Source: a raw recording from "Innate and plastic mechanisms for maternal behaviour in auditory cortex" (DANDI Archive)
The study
The authors image calcium in excitatory or inhibitory neurons of the auditory cortex of female mice while playing pure tones, recorded pup distress calls, and calls morphed to be faster or slower. They ask how much of the cortex's sensitivity to pup calls is innate, and how experience with pups and oxytocin shape it.

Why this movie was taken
It is one of many recordings made to compare responses to calls with common ('prototypical') and other intervals between syllables. The mouse is a virgin female, 24 h after her first pup retrieval. Earlier, while she was co-housed with a mother and litter, slowed calls were played while her oxytocin neurons were inhibited with halorhodopsin. Here two-photon imaging in vivo shows synapsin-driven GCaMP6f in neurons, brighter as calcium rises with firing. The session name lists one non-prototypical call (j1a) and two prototypical calls (j5b, j6b); sound times are not stored. One grey panel, 232 frames, about 0.26 s apart, 0 to 59.14 s: an excerpt of a longer recording (raw frames 162-395 of 1220). Running mean of 3 frames (0.8 s), light smoothing, fixed contrast; no correction for motion or bleaching. Scale not recorded; the picture may be rotated or mirrored. The excerpt was not chosen for content and may be uneventful.

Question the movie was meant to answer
Do auditory cortex neurons in this mouse change their calcium signal while prototypical and non-prototypical pup calls are played, and which cells do so?

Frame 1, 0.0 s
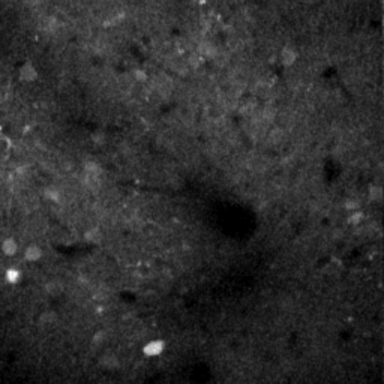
This is a living patch of auditory cortex, where excitatory and inhibitory neurons share a dense neuropil of dendrites and axons. When a neuron fires, calcium enters through voltage-gated channels and GCaMP6f brightens; known kinetics give a fast rise and a decay over hundreds of milliseconds, so with this averaging a short burst should appear as a soma flashing for about a second or two. Synapsin drives the sensor in both neuron classes, so brightness alone cannot identify a cell's type. The experiment asks which cells respond to pup calls with common or altered syllable timing, one day after this virgin female first retrieved a pup; oxytocin is thought to help tune that response.

At this moment most of the network looks quiet: scattered somata stand only slightly above the diffuse neuropil, including two neighbouring round cells that are evenly filled. Just beside that pair one compact cell is very bright, as is an oval cell farther off. Either could be firing, but a single frame cannot separate high calcium from heavy sensor expression, and steady brightness would favour the latter. Blood vessels carry no sensor, so they probably account for the dark streaks and the large central void, whose blurred surround suggests shadowing by an overlying vessel.

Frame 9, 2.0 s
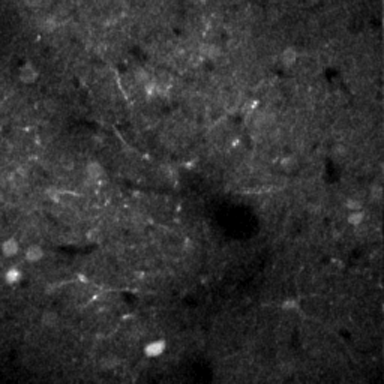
Axons and dendrites across the field are probably taking up calcium in a short spell of activity. A branching process at the lower left emerges first, before 1 s. Beaded segments above the central void strengthen most by 1.8 s, branches near a small vessel roughly double by 2.0 s, and a small cell body with fine radiating processes appears last, doubling between 1.5 and 2.0 s. Firing would light thin neurites in this way while sparing cells that stay silent. Movement is the rival explanation: the tissue slides slightly, and the ring-like soma sharpens as the first blurred frames settle. However, the pattern of dim somata and vessel shadows stays the same, so a new layer is unlikely to have replaced the old one, although a small depth shift could still exaggerate processes this thin. A curled process at the edge of the tissue fades gradually rather than vanishing, which also suits falling calcium.

The large somata show no clear shared transient. The oval cell stays equally bright, and its compact counterpart dims modestly. Without sound times, no call response can be assigned.

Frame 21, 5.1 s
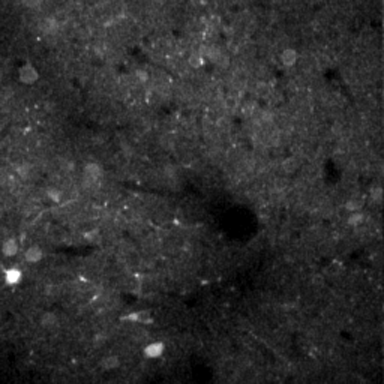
The neurites are finishing one round of calcium signals and starting another, because they fade gradually over an unchanged background of somata and vessels. Branches near the small vessel brighten together to a peak near 3 s, more than three times their starting level, then fall to about half over the next two seconds, the quick rise and slower fall expected after firing. The thin segments above the void are lost by about 3.6 s, and the small radiating cell loses its fine processes before its soma, which is nearly gone by 4.4 s. Thin processes would clear calcium sooner than a soma. The tissue blurs and slides briefly near 3.5 s, so some of these steps could be exaggerated by movement. By 5.1 s a forked, spindle-like profile lights up near the oval cell, and the soma at the upper right shows a crisp rim around a darker centre, as expected when GCaMP6f is excluded from the nucleus.

The compact cell probably fires strongly: after a dip it climbs from about 3.3 s to the top of the display by 4.1 s and holds there, while its two round neighbours and the oval cell barely change. A short stub at its edge may be its own process filling with calcium. No call response can be assigned.

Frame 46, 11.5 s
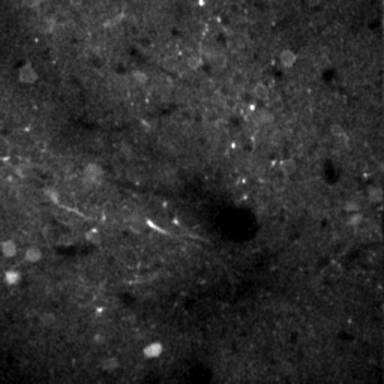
The compact cell's calcium is falling, probably as sustained firing tapers off. It stays at the top of the display to about 7.5 s, then dims to 11.5 s with a small rebound near 9.7 s, while its two round neighbours and the oval cell hold nearly constant. A single spike's GCaMP6f signal decays in about 0.14 s (PMC6664352), so a fall over several seconds needs firing that wanes gradually, or calcium held by heavy buffering.

Several neurites carry their own calcium signals, each with its own timing. A varicosity beside the void brightens almost threefold from 7.2 to 8.2 s and fades over the next three seconds, and a process above and to its left peaks at 8.7 s. The tapered process left of the void grows from about 9.2 s and is strong by 11.5 s; another, leading from a triangular soma, emerges by 10.5 s although that soma hardly brightens. At 10.8 s a loose chain of puncta above the void rises within half a second to about three times its level, consistent with boutons along one active axon. The main somata and vessel shadows stay unchanged, so refocusing is a weak explanation. Without sound times, none of this can be called a call response.

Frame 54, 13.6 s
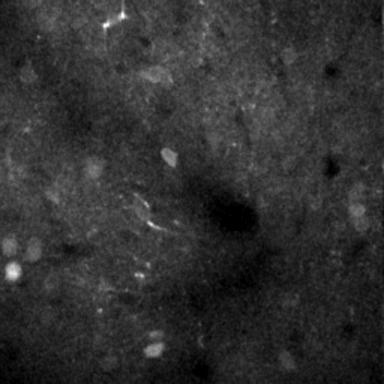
The brain has shifted abruptly, so a different layer of neurons is now being sampled, probably because the mouse moved. Between 13.3 and 13.6 s a filled soma appears beside the void, another next to the oval cell and a spindle-shaped one higher up, while the ring-like soma at the upper right blurs. Calcium entry could not redraw so many cell outlines together or blur the sensor-free void.

The real activity comes earlier. A process near the upper edge, scarcely visible until 12.3 s, triples in brightness by 13.1 s while the larger somata and vessel shadows hold steady. That fits calcium rushing into a dendrite or axon, and its fall cannot be followed because the jolt intervenes. The puncta above the void had already lost more than half their brightness over the two seconds before the jolt, in step with one another, as expected if calcium were clearing from boutons of one axon. The neurite from the triangular soma fades too.

The compact cell keeps dimming to 13.1 s, so its calcium was still falling; its sudden brightening at 13.6 s belongs to the jolt and cannot be read as firing. No call response can be assigned.

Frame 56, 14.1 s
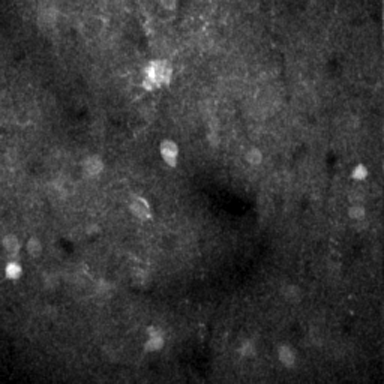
The brain is still moving through the focal plane, so the imaged layer of neurons keeps being replaced; most of these brightenings need no new firing. A soma at the right edge of the tissue first appears at 13.8 s, already bright. Another beside the void and one near the lower edge join only at 14.1 s. Because new cells enter at each step, the shift I called abrupt was probably several movements. The two-part soma left of the void may be one cell averaged over two positions, or two adjoining cells.

The spindle-shaped soma higher up is replaced by a much brighter, mottled cell with fine radiating processes. Calcium entry may contribute, but the changed outline means a different slice, or even a different cell, is being viewed. Its bushy form recalls an astrocyte, although synapsin should favour neurons.

The intense process near the upper edge fades and is gone by 14.1 s, so its loss cannot be read as calcium decay. The compact cell is bright again within two frames of its dimmest point; in moving tissue this says which part of the cell is being cut, not how much it fires.

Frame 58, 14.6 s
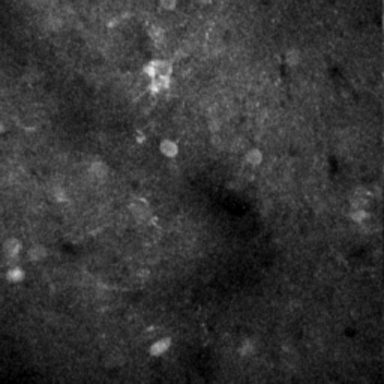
The brain is still moving through the focal plane, and the imaged neurons change too abruptly for calcium decay to explain it. The soma at the right edge of the tissue stays intense through 14.3 s, then is gone at 14.6 s, with a dimmer profile below it. It appeared at 13.8 s, so it spans exactly three frames, as expected if one raw frame caught it and the running mean spread it out. Likewise, the two-part soma left of the void loses its lower half by 14.3 s, leaving one round cell. This favours two averaged positions over the adjoining pair I suggested.

The lower soma becomes a tilted oval, and the mottled cell opens into a mesh of bright strands around dark gaps. Firing could not reshape either this fast. The mesh fits a slice through a branching or vacuole-like cell body, so its type stays uncertain. The compact cell dims and softens, probably through refocusing. The two round somata beside the void hold steady from 14.3 s, without a detectable transient.

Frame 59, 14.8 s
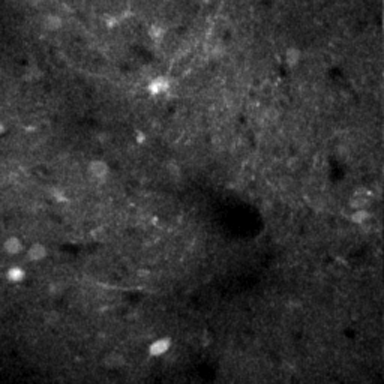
The brain has shifted back toward another focal plane, so the tissue layer in view changes again without any need for new firing. The two round somata flanking the top of the void vanish in a single step. GCaMP6f decay could not do this, because it would leave their resting fluorescence behind. Such an all-at-once loss after averaging suggests they were caught in only one raw frame, so the steadiness I noted for them says nothing about their activity.

The mesh-like cell collapses into a smaller, very bright body with fine processes rising from it. This is probably another slice through the same cell or its neighbour, and its calcium cannot be compared across the step. The void gains a sharp lower edge, consistent with a vessel now cut in focus. The compact cell recovers brightness while its two round neighbours and the oval cell sharpen, which supports refocusing rather than renewed firing.

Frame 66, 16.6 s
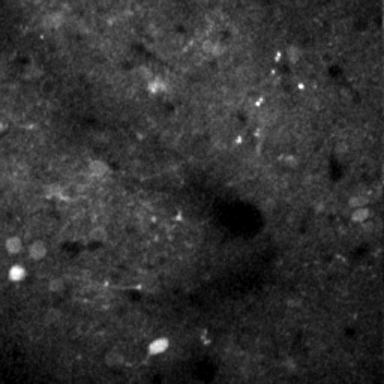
An axon passing above the void is probably firing again. One punctum brightens faintly by 15.4 s, several more join by 15.9 s, and the row is intense from 16.1 to 16.6 s, with a short stalk beside it. Their compact, separated shapes suit boutons. At least two of these puncta lie at sites that lit up around 11 s, and the tissue now sits at a different position and slightly different depth, so the same boutons appear in both and a rise in calcium explains them better than refocusing alone.

The bright cell that followed the mesh loses its long processes and much of its brightness between 15.1 and 16.4 s. The tissue hardly shifts sideways during the first second of this fade, so falling calcium in a cell that had just fired is at least as likely as slow refocusing. The cell belongs to a layer brought in by the jolt, however, so its starting level is unknown. Beads emerge on the lower neurite and a tail on the oval cell. The compact cell, its round neighbours and the oval cell hold roughly steady once the tissue settles, so no somatic call response is evident.

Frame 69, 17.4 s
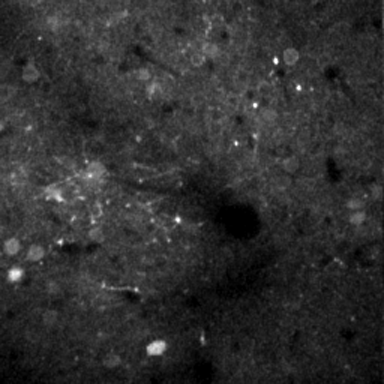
A mesh of fine axons or dendrites left of the void probably fires together, although the brain is also sliding back and some of the mesh may be coming into view. A few strands show by 16.9 s, and by 17.2 to 17.4 s there are curved and beaded segments, a bright spot beside the paired dark vessel profiles, and a thin process running to a spot on a pale soma. The middle of the mesh and the spot on the pale soma both roughly double within a second, and the triangular soma beside them brightens too. Many neurites in one small area rising at once suits a shared input or one neuron's branches. Over the same steps the whole tissue moves sideways, the soma near the puncta sharpens to a rim, another sharpens at the upper left, and the oval cell loses its tail, so depth cannot be excluded.

The puncta above the void stay bright, but their doublets collapse into single spots by 17.2 s with similar spacing and direction. Several of the boutons I counted were therefore probably one structure averaged over two positions.

The compact cell softens slightly and its round neighbours hold steady, so no somatic response is evident in them.

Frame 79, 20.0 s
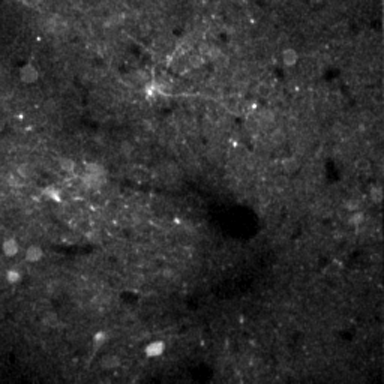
Several neurons now show calcium signals in turn. The mesh left of the void peaks between about 17.9 and 18.7 s, then fades to separate dots by 20.0 s, and the thin process leading to the pale soma fades with it. The tissue slides away and back meanwhile, yet the mesh stays lit through both movements, which favours activity over refocusing. The triangular soma, or the process crossing it, stays at its brightest to 20.0 s, the first sustained rise seen there.

Higher up, the hazy patch left where the bright radiating cell had been becomes a compact soma again, with one long process and several finer branches. It roughly doubles in less than a second to a peak at 20.0 s, and the processes light with the soma, as when spikes spread from a soma into its dendrites. A small tailed soma beside the oval cell triples from 19.2 to 20.0 s. The tissue is settling back towards its original position, so some of this may be the layer returning, but resting somata elsewhere do not brighten with them.

In the chain above the void the uppermost punctum is lost and the next one dims, while the lower two stay bright, so these may belong to more than one axon. The compact cell dims while its round neighbours and the oval cell hold, consistent with waning calcium. No call response can be assigned.

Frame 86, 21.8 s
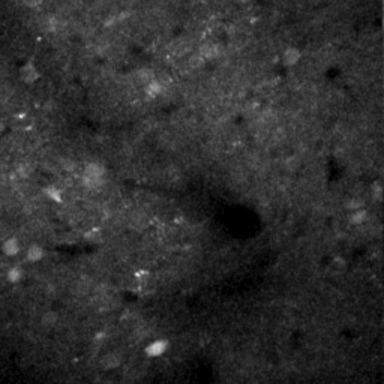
The cells that lit up near 20 s are losing calcium. The radiating cell falls to half its rise in about 1.3 s, its long process is lost by about 21.0 s and only a hazy patch is left by 21.8 s. The tailed soma beside the oval cell peaks at 20.2 s and fades with its tail at a similar rate. The bright puncta above the void dim to traces, and the triangular soma starts to dim after 21.0 s. Smooth falls over a second or two, in tissue whose resting somata and vessels stay in place until about 21.5 s, fit calcium clearance better than a change of layer.

Other neurites become active as these fade. A bright spot on the pale soma beside the elongated vessel profile is strong from 21.0 s. From 21.2 s another appears with a thin stalk next to a smaller vessel profile, intensifies, and by 21.8 s has become a short row of beads. The oval cell lengthens in the same last step as the tissue jolts slightly, so averaged positions may explain the row, though not the brightening itself, which began earlier.

The compact cell continues its slow decline and its round neighbours show no clear transient. No call response can be assigned.

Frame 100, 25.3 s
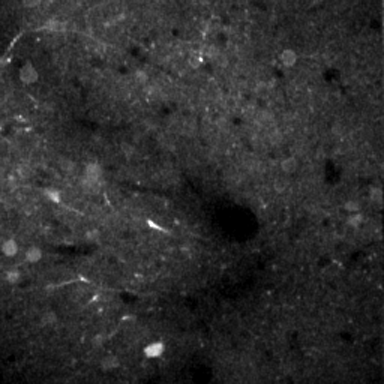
Several separate neurites fire one after another while the tissue layer stays the same. The tapered process left of the void, probably a dendrite, brightens about threefold from 22.3 to 25.1 s. A long arched fibre at the upper left, absent at 23.6 s, triples in brightness between 23.8 and 24.8 s and is visible along much of its length. The triangular soma's neurite returns between 23.3 and 24.6 s, and several branches near the small vessel profile begin to rise together from 24.3 s and are bright by 25.3 s. Dim somata and vessel shadows keep their pattern throughout, so calcium entry is the better explanation; a brief slide of the tissue near 24.5 s could only exaggerate part of it. The bead row beside the small vessel collapses into one spot by 22.3 s, supporting averaged positions over several boutons.

The oval cell brightens by about 30% between 24.1 and 24.8 s and then starts to fall, perhaps a small transient, although the same slide may contribute. The compact cell grows steadily dimmer and looks patchy by 25.3 s. Its calcium is probably reaching a low level, because its two round neighbours, a fine process running between one of them and it, and the nearby vessel are all still cut as before. No call response can be assigned.

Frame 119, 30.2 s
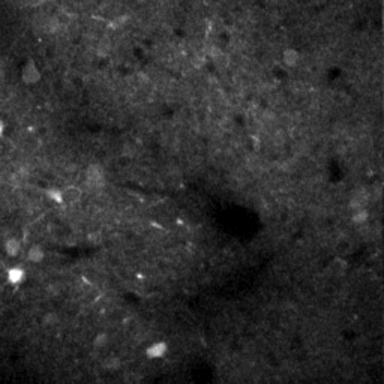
The compact cell probably has a new, strong calcium rise. It stays dim through 28.7 s, then climbs to the top of the display by 30.2 s, at least tripling in about a second and a half, with a short stub that fits its own process filling with calcium. Its two round neighbours and the oval cell do not brighten, and much of the climb comes before the tissue starts to slide at about 30 s. A thin ring-shaped profile and a fine neurite near the triangular soma appear by 30.2 s, so a slight change of depth may add to it at the end. The earlier dimness therefore reflects low calcium more than a slice through the cell's edge.

Earlier, the branches near the small vessel peak together at about 26.6 s, nearly four times their starting level, and fall to half in under two seconds. Their brightness moves in close step, as expected for parts of one neuron or for fibres sharing an input. A varicosity with a curved fibre beside the tapered process triples between 25.3 and 26.4 s and stays bright for about two seconds, while the arched fibre fades smoothly by 26.9 s. Each neurite follows its own time course over an unchanged background, which favours firing. No call response can be assigned.

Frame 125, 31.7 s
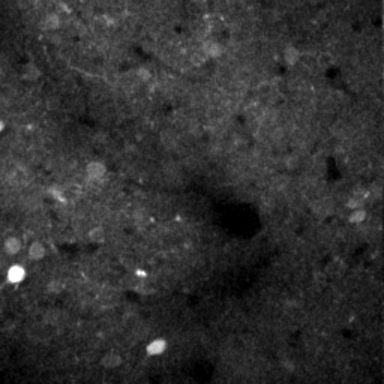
The compact cell stays at very high calcium, while the brain slides to a slightly different depth. Its soma looks rounder and larger from 30.7 s, with fine processes around it, and its brightness is at the limit of the display, so the size partly reflects saturation and partly a section nearer its centre. Its two round neighbours brighten only slightly, and the oval cell changes little. The surrounding layer does change this time: the thin ring and fine neurite near the triangular soma fade, a soma above them gains a clear outline, and a long fibre emerges at the upper left. The fibre may be a resting process brought into focus.

The bright varicosity near the small vessel dims and spreads by 30.7 s, then returns as an intense pair by 31.2 s, with a thin stalk briefly visible beneath it. The pair persists to 31.7 s while nearby somata remain single and sharp, so two adjoining varicosities are likely, and averaging may not fully explain the bead row at 21.8 s. Local calcium and the new depth could both contribute to their brightness. No call response can be assigned.

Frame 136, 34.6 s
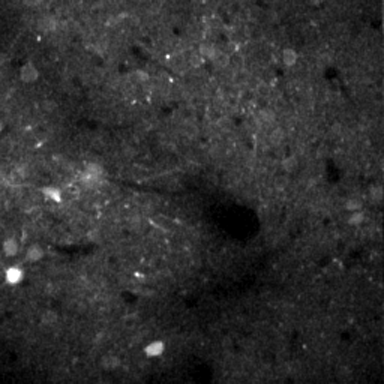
The brain stays slightly displaced until about 33.8 s and then jolts back, so movement and activity overlap here. From 32.3 to 33.5 s the long upper-left fibre fades while scattered puncta strengthen above the void and fine processes gather between the triangular soma and the large pale soma beside it. Puncta this compact could be axonal boutons with rising calcium, but gradual refocusing would look similar. At 34.1 s the compact and oval cells stretch along the same diagonal and several puncta double, which marks movement within the averaged frames.

After the jolt the original layer is back, and the triangular soma is now clearly brighter than when that layer was last in view, while the pale soma has brightened and carries a bright spot. These two neighbours are therefore probably active, since returning to a familiar layer should have restored their earlier brightness. The faint soma by the elongated vessel is nearly lost, and a thin neurite emerges left of the void.

The varicosity pair stays distinct through 33.5 s while nearby somata remain single, supporting two adjoining swellings. The compact cell stays at the top of the display throughout, in both layers, which fits sustained high calcium. No call response can be assigned.

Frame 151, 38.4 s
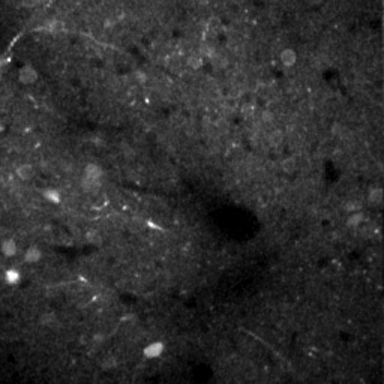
Neurites that were active around 24 to 26 s fire again, now with the tissue back at its usual depth. The tapered process left of the void strengthens from 34.8 s and is intense by 36.4 s, and the triangular soma shows a neurite at 36.4 s while that soma itself dims. At about 37.4 s the arched upper-left fibre and the branches near the small vessel begin to rise together, the branches more weakly than before, and a straight fibre beyond the oval cell shows by 38.4 s. The same pairing of arched fibre and branches suggests that they share an input or belong to one active group. Small slides of the tissue between 35 and 37 s explain why the tapered process looks doubled at 35.3 and 37.1 s but single at 36.4 s. They do not explain the later rises, which start as the tissue comes to rest. The varicosity pair vanishes by about 36.4 s and the pale soma loses its bright spot, both over about a second, as when calcium clears.

The compact cell comes down from the top of the display after about 37.4 s and its outline shrinks, but it remains far brighter than at 25.3 s, so its calcium has only begun to fall. No call response can be assigned.

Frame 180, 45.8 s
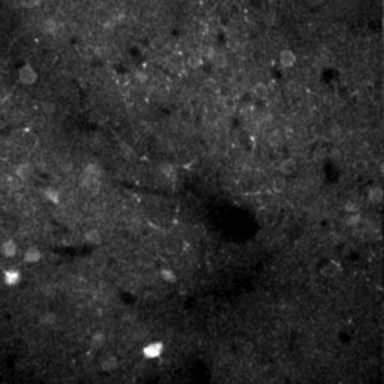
The oval cell fires strongly for the first time in this recording. It holds level through 41.2 s, rises within about a second to the limit of the display by 42.2 s, nearly doubling at least, and stays there for more than two seconds before a slow decline begins. Short processes at its edge light up as the soma does, as expected when spikes carry calcium into the nearby dendrites. The tissue is at rest and dim somata and vessels keep their pattern, so a new slice is unlikely; its more angular look comes mainly from these bright stumps and a saturated soma. Its earlier steady brightness was therefore a resting level, which does not exclude activity. A curled process at the edge of the tissue peaks just before it, at 41.2 s.

Other neurites follow. The arched fibre and the straight one beyond the oval cell are mostly lost by 39.7 s. By 43.3 s a long beaded fibre, a forked process and a segment bordering the void emerge together, and by 45.8 s they fade into puncta. A small soma below the void's near side is visible by 43.8 s. The compact cell, in decline since 38 s, brightens sharply again from 43.5 to 44.3 s, about two seconds after the oval cell, so the two are not driven in step. No call response can be assigned.

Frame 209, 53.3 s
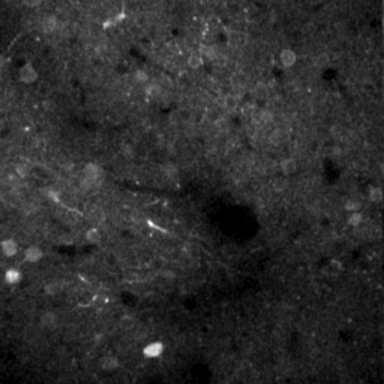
A series of neurons and neurites fires in turn over an unchanged layer, including one soma not seen active before. The ring-like soma at the upper right, where the sensor is excluded from the nucleus, brightens by roughly a third within about half a second to a peak at 49.4 s, shows a thin process at its side, and is back near rest by 50.4 s. A rim that brightens without changing shape is the clearest single-cell calcium transient here, of the length expected from a short burst.

Just before it, the radiating soma near 20 s lights up again with its processes, peaking at 47.9 s and halving in about 1.5 s. From about 49 s the arched upper-left fibre and the branches near the small vessel rise together, peak at 50.2 to 50.7 s and decay, repeating their earlier pairing. A short, thick process at the upper edge peaks at 52.5 s, resembling the one at 13 s, and the triangular soma's neurite and the tapered process sharpen by 53.3 s. Their varied timing fits separate activity better than a drift through depths.

The oval cell declines smoothly all through, so its calcium is clearing slowly or its firing is tapering. The compact cell peaks again near 49 s and then dims, while its round neighbours hold nearly steady. No call response can be assigned.

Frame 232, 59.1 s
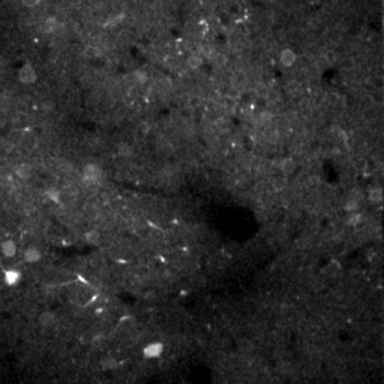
Much of the local network becomes active together late in this interval. The tapered process peaks at 54.0 s and fades, and the triangular soma's neurite is lost by 55.3 s. After a few small slides of the tissue, branches near the small vessel emerge at 56.8 s and are intense by 58.1 s. Puncta of the chain above the void, a bright spot on the pale soma, a long winding fibre by the triangular soma and beaded clusters near the upper edge join within about a second of 57.1 s. The compact cell climbs from 56.8 s and reaches the top of the display near 58 s. Such near-synchrony suits a shared input, such as a sound or a change in arousal as the mouse moves, though nothing here says which. Refocusing is unlikely, because the tissue is back at rest by 57.3 s while the signals are still rising, and the void, vessels and dim somata look as they did before. New puncta left of the void appear by 59.1 s as others start to fade.

Not every cell joins. The compact cell's round neighbours, the ring-like soma and the oval cell show no matching rise; the oval cell has only a slight bump over its slow decline. The excerpt ends with clear activity but no call response assignable, because sound times are missing.

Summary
Excitatory and inhibitory neurons share this patch of auditory cortex; when one fires, calcium enters and GCaMP6f brightens. Most dim somata stay steady, but a few cells and many thin neurites are clearly active. The compact cell rises and falls several times: high at 4 to 7.5 s, low at 25 to 28 s, at the display limit from 30 to 38 s, and rising again near 44 and 58 s. The oval cell nearly doubles within a second at 42 s and then declines over more than ten seconds. The ring-like soma gives one brief transient at 49.4 s, and a radiating cell fires near 20 and 48 s. Branches near a small vessel light up together near 3, 26, 38, 51 and 58 s, and many neurites join in near 57 s.

From about 13.3 to 14.8 s the brain jolts, probably because the mouse moved, and different somata enter the imaged layer; a smaller displacement lasts from about 30 to 34 s. Outside these periods the pattern of resting somata and vessels hardly changes, whichever neurites are bright, so calcium explains most brightening better than refocusing. Boutons under 1 µm are more sensitive to small depth shifts than somata (PMC7318612), so single puncta remain less certain.

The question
Cells do change their calcium, but this movie cannot say whether calls drive them. Without sound times, no brightening can be matched to a call, and prototypical calls cannot be told from the non-prototypical one. The active somata are the compact, oval, ring-like and radiating cells, and probably the triangular and pale somata at 17 to 20 s and near 35 s. The two round cells beside the compact cell stay within about 10% of their usual level. One of them rises more than fourfold in another recording of the same field, from this mouse with prototypical calls, so it is able to respond and was simply quiet here. The compact and oval cells also rise and fall there at the same layer. Changes around 14 s are unusable. Stimulus times are the essential missing piece; motion correction would help with the puncta.

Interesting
1. Branches near the small vessel brighten five times as a group, in close step, three times with the arched fibre. They could be dendrites of one neuron, or fibres sharing an input. Fairly confident that they are active, unsure why they are linked. Test with fast volumetric imaging and tracing of a filled neuron, aligned to the calls.

2. The compact and oval cells stay bright for many seconds, although one spike's GCaMP6f signal decays in about 0.14 s (PMC6664352). They may fire in long trains, perhaps as interneurons, or heavy expression may hold calcium. Nucleus-filled cells can show abnormal activity (PMC9699699), and these two look evenly filled. Moderately unsure. Test by targeted patch recording, then by interneuron markers.

3. Bursts of brightening tend to follow small tissue movements by 0.3 to 0.8 s, as near 57 s. Sound or arousal might trigger both, or residual motion might mimic activity. The link is weak, so low confidence. Test with body-movement video and a calcium-insensitive second fluorophore.

4. A mottled, bushy cell appears at 14.1 s close to the radiating cell. These may be one neuron at two depths, or the first may be an astrocyte or an unhealthy cell. Very unsure. Test with a depth stack, then NeuN and astrocyte staining.

